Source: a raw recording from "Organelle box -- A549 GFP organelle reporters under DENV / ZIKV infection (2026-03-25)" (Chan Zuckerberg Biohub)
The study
Live A549 human lung adenocarcinoma cells, each well carrying one GFP-tagged organelle marker, were imaged in 3D every 6 h on a spinning-disk confocal under four conditions: two uninfected wells, one Dengue-infected and one Zika-infected.

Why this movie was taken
It is one of 8 Zika fields (well D3) with the ACTB marker; with it go 6 Dengue fields (C3) and 15 uninfected fields (A3, B3), for comparison at the same fixed contrast. It was not chosen for what it shows and may be uneventful. Left: GFP-tagged ACTB (actin cytoskeleton), a maximum projection that may miss part of the cells' depth, shown with gamma 0.7; the brightest parts can saturate. Right: label-free phase reconstructed from brightfield, one plane. Four frames, at 0, 6, 12 and 18 h after the first; filming began a few hours after virus was added, exact delay and dose not given. 0.353 µm per pixel. No channel reports which cells are infected. Cells can move, divide or detach unseen between frames; bleaching, drift and focus are uncorrected. Fields of one well may overlap and are not independent replicates.

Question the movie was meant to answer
In a Zika-exposed well, do the GFP-actin signal, cell shape or cell number change over 18 h, and if so, how?

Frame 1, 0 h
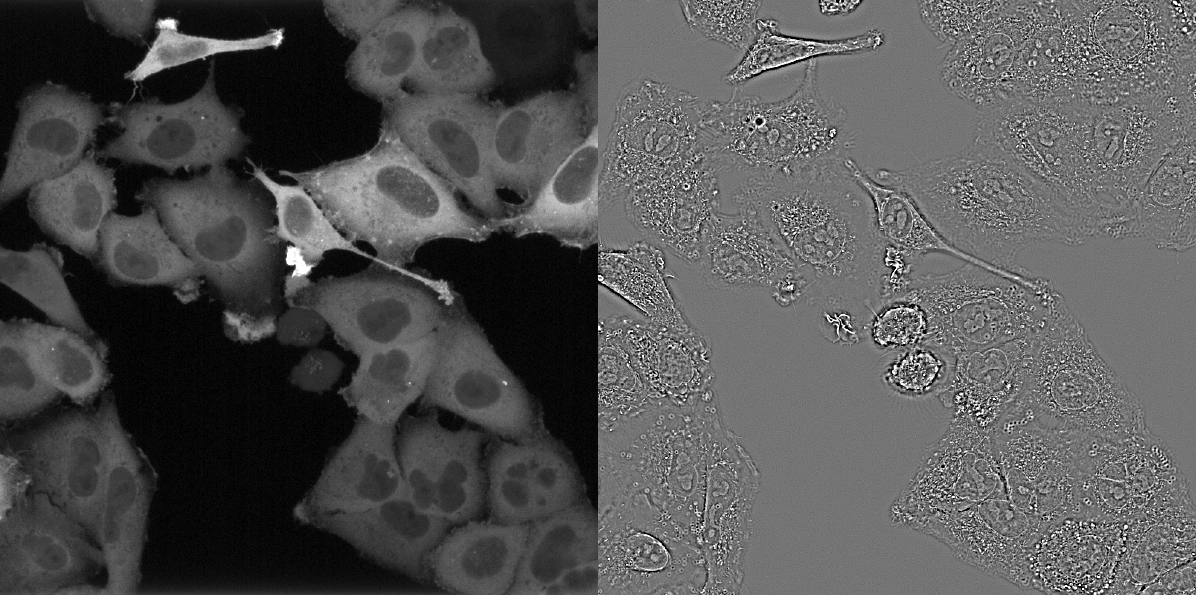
These A549 lung epithelial cells keep β-actin cycling between soluble monomers and filaments. The filaments support the cortex, pull on adhesions and drive protrusions at free edges. GFP-ACTB reports both pools, so a brighter cell may simply hold more tagged protein or be thicker in projection, rather than having more filaments. Zika replicates on ER membranes and in other work it can kill cells, although A549 cells with intact RIG-I sensing resisted killing at a low dose [PMC7349056]. The experiment asks whether any effect shows here over 18 h, though nothing marks which cells are infected.

Most cells are now spread and attached in loose islands with open substrate between them. Their GFP-actin is mostly diffuse in the cytoplasm and weaker over the nuclei, with small puncta and ruffled or spiky free margins but few obvious stress fibres. Expression varies widely between neighbours. One bright, spindly cell extends a long process to a ruffled tip, probably a migrating cell's protrusion or an unretracted tail. Several cells in the lower island have lobed or multiple nuclei, which can reflect earlier division errors. Two rounded, granular cells of equal size, about 18 µm across, lie side by side with matching weak GFP-actin, smooth outlines and fine retraction fibres. They are probably daughters of a division that has just finished; dying cells are less likely, and their dimness fits a low-expressing parent. Similar round pairs occur in uninfected cultures.

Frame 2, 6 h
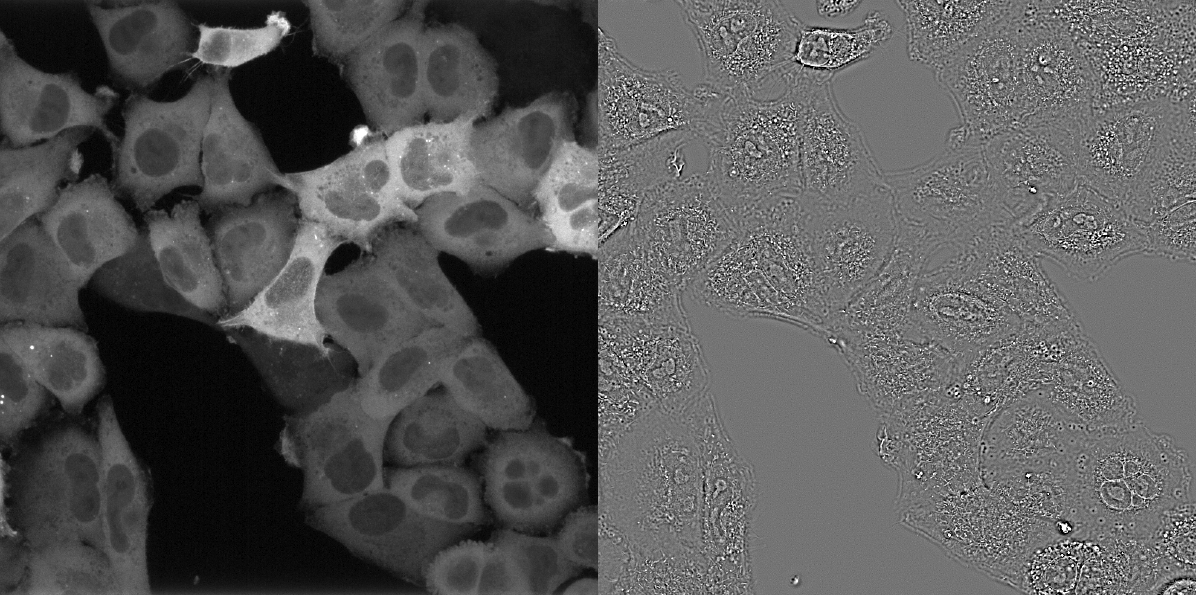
The cells are still adhering, spreading and rearranging, with no clear loss of cells over these 6 h. The upper and lower islands have joined through the centre, as cells moved or spread into the gap. The spindly bright cell is probably the broad, triangular one now in the middle, its long process withdrawn, so that process was reversible. The bright cell near the top has also shortened.

The two rounded, dim cells are gone, and two equally dim, flat cells now line the central gap, one almost on the same spot and one farther along its edge. They are probably the same daughters, respread after division.

The large bright cell appears replaced by two similarly bright cells, probably after an unseen division. Both have irregular nuclei, one with a small separate nucleus. A granular cell in the lower island, which had one nucleus, now shows two with a thin boundary between them, so it has probably divided or become binucleate. Several other nuclei are crescent-shaped. Zika replication membranes gather on one side of the nucleus in A549 cells [PMC13288479] and might press on it, but lobed nuclei were present at 0 h and kidney-shaped ones occur in uninfected cultures, so this is not evidence of infection.

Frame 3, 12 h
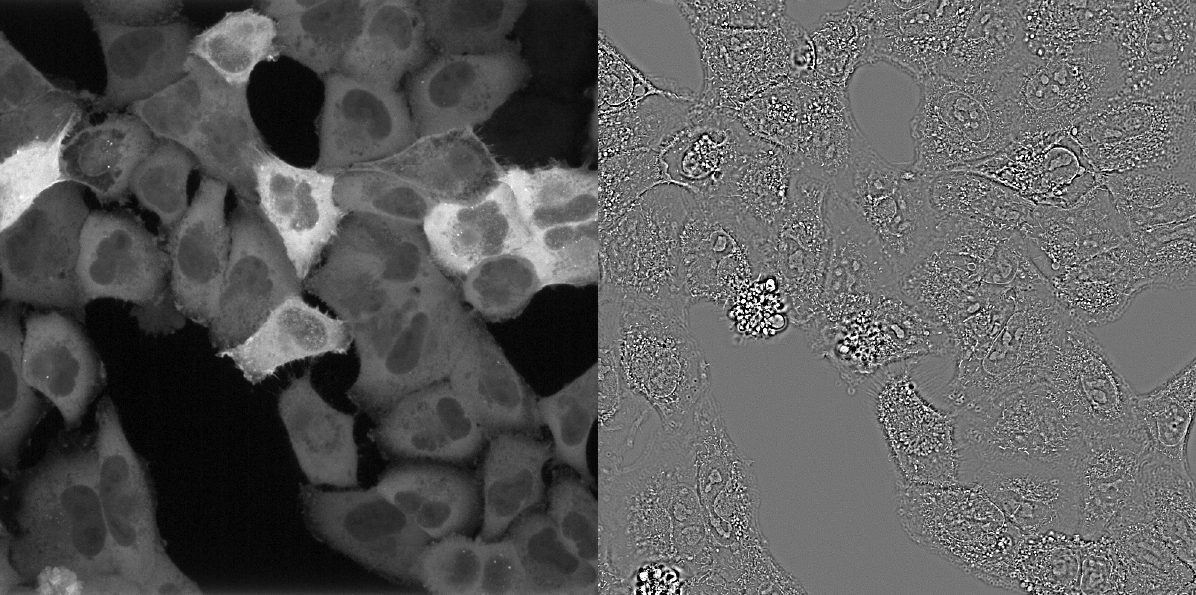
The sheet keeps rearranging, but the first good signs of cell death in this field appear. At the edge of the central gap, where one dim, flat cell lay, phase now shows a cluster of coarse, blister-like bodies with the same weak GFP-actin, so that cell probably fragmented by apoptosis. The second dim cell has also disappeared. Coarse bodies near its site lie over or inside the bright, formerly spindly cell, which has moved in; they may be its remains, but this is less certain. A third cluster, rich in GFP-actin, lies at the lower edge. At upper left, a cell's nucleus is surrounded by actin-poor spaces and overlain by coarse granules, suggesting vacuolation or injury. Zika could cause this, but nothing marks infection and a similar blistered cluster forms in an uninfected field.

Most cells remain spread and attached. The two bright, probable sister cells have separated, and dimmer neighbours now lie between them, so junctions are still being exchanged. Both are about a quarter brighter and one looks more compact, which could be thickening or more tagged protein rather than actin assembly. A tapered neighbour carries marginal actin and fine spikes, suggesting protrusion or retraction fibres. Below the central bright cell, a neighbour has drawn back, leaving retraction fibres across bare substrate. The upper gap has narrowed as cells moved into it. There is no field-wide collapse of actin.

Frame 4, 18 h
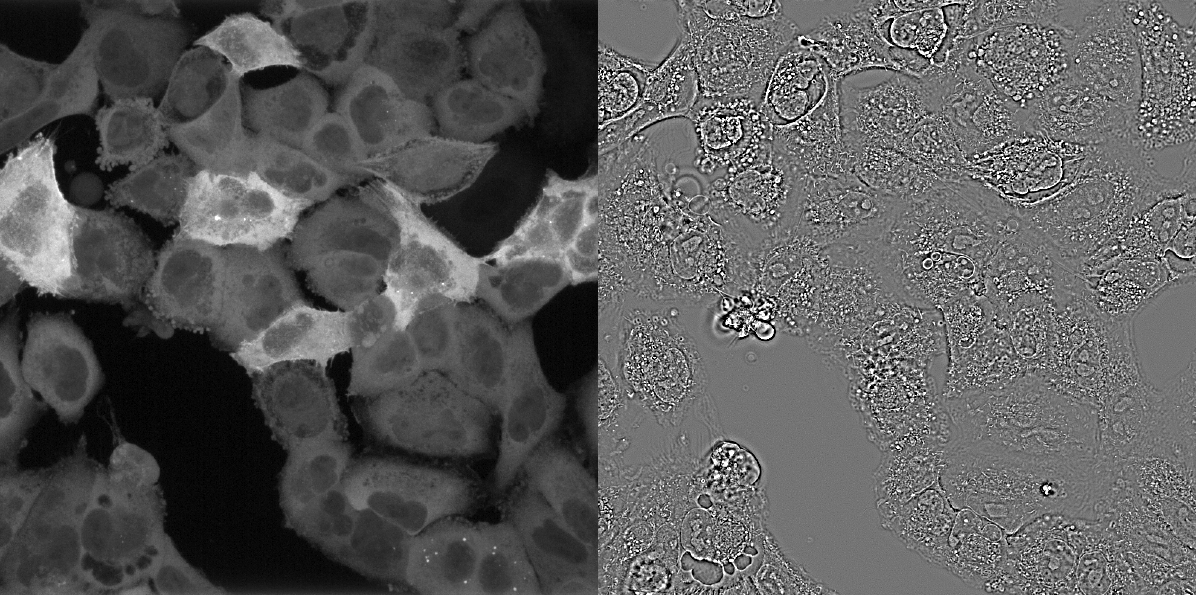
The epithelial sheet keeps remodelling while damage spreads to several scattered cells, though actin still does not collapse across the field. The compact bright cell has stretched, with parallel GFP-actin bundles in its tapered end. This suggests renewed contractile pulling on adhesions, so its compaction was reversible. The other bright sister has broadened, and its neighbours have almost closed the upper gap. The central gap remains open.

One cluster of fragments persists at the gap margin. Coarse bodies at the second site remain, looser, between the intact bright cell and the neighbour below, which now has blebbed edges and an actin-poor rim around its nucleus. The lower-edge cluster is now a round, granular body within the sheet, possibly engulfed. Another rounded body with bright inclusions lies beside the central bright cell; it may be a dying cell or engulfed debris.

At upper left, a cell is ringed with blebs, two neighbours have blebbed margins, and a smooth sphere about 12 µm across, probably a detached bleb, lies nearby. At lower left, a granular cell has rounded up beside a cell with large, actin-poor vacuoles, the biggest about 14 µm wide, whose crescent nucleus curves around a granular body. Two cells near the top also have actin-poor spaces beside their nuclei. Such vacuoles recur in another field of this Zika well but were not seen in three uninfected fields at 18 h. That fits Zika-induced, ER-derived vacuolation known from other cells [PMC6971992], but infection is unmarked and stress in this one well could also explain it. Cell number shows no collapse.

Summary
A549 cells use cortical actin to hold their shape, pull on adhesions and drive protrusions. Here they kept doing so for 18 h while damage appeared in a growing minority. At 0 h, loose islands carried mostly diffuse GFP-actin with ruffled or spiky margins, and two round, dim cells were probably newly divided daughters. By 6 h the islands had joined, a long process had probably been withdrawn, the dim pair had respread, and two bright cells lay where one had been, probably after an unseen division. By 12 h, blistered fragments lay where one dim cell had been, most likely after apoptosis, and the other had vanished near a second cluster, although 6 h gaps leave identities uncertain. One cell had actin-poor spaces around its nucleus. The remaining sheet exchanged neighbours and narrowed its upper gap. By 18 h, one compact bright cell had probably stretched and formed actin bundles, and that gap was almost closed. Fragments persisted, and several cells had blebbed, rounded or become vacuolated.

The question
Partly answered. GFP-actin shows no field-wide loss or collapse: its median level in cells stays within about 10% from 0 to 18 h, as in three uninfected fields. Cell number does not fall; by eye, nuclei rise from roughly 37 to more than 50, and cells spread from about 65% to 80% of the field, though migration into view contributes. Uninfected fields fill in too. Shape does change: beside reversible spreading, fragmentation, blebbing and vacuolation increase from 12 h. Coarse phase texture covers 19% of the cell area at 0 h, 12% at 6 h, 26% at 12 h and 40% at 18 h. It also rises from first to last frame in two other fields of this Zika well (28 to 51% and 14 to 28%), but falls in three uninfected fields (18 to 10%, 18 to 11%, 23 to 6%). Focus affects this measure, and one 12 h frame of another Zika field was out of focus. The pattern therefore fits a Zika effect on cell structure rather than on total GFP-actin. All the Zika fields share one well and infection is unmarked, so replicate wells and viral staining are needed.

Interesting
1. Indented nuclei. Crescent or lobed nuclei seem commoner at 6 and 12 h than at 0 h, and at 18 h one curves around a granular body about 12 µm wide. Zika replication membranes gather on one side of the nucleus in A549 cells [PMC13288479] and could press on it, but kidney-shaped nuclei also occur in uninfected fields, and aneuploidy or division errors could explain them. Confidence is low. Nuclear shape could be scored blind across all conditions, then matched to dsRNA or NS3 staining.

2. Paired death. The two dim cells, probably sisters, both disappear within the same 6 h interval; one clearly leaves fragments of matching dimness, the other less clearly. Shared inheritance or exposure could synchronise death, or it could be coincidence. Confidence is low to moderate. Imaging every 10 minutes with a caspase-3 reporter and lineage tracking would test this.

3. Vacuolation. Actin-poor spaces surround one nucleus at 12 h, and by 18 h several cells have them, the largest about 14 µm wide. They recur in another field of the Zika well and were not seen in three uninfected fields at 18 h. They could be swollen ER, as in Zika-associated paraptosis-like death [PMC6971992], or macropinosomes or phagosomes. The vacuoles are clear, but their origin is not. ER and LAMP1 markers, dextran uptake and viral staining could separate these.

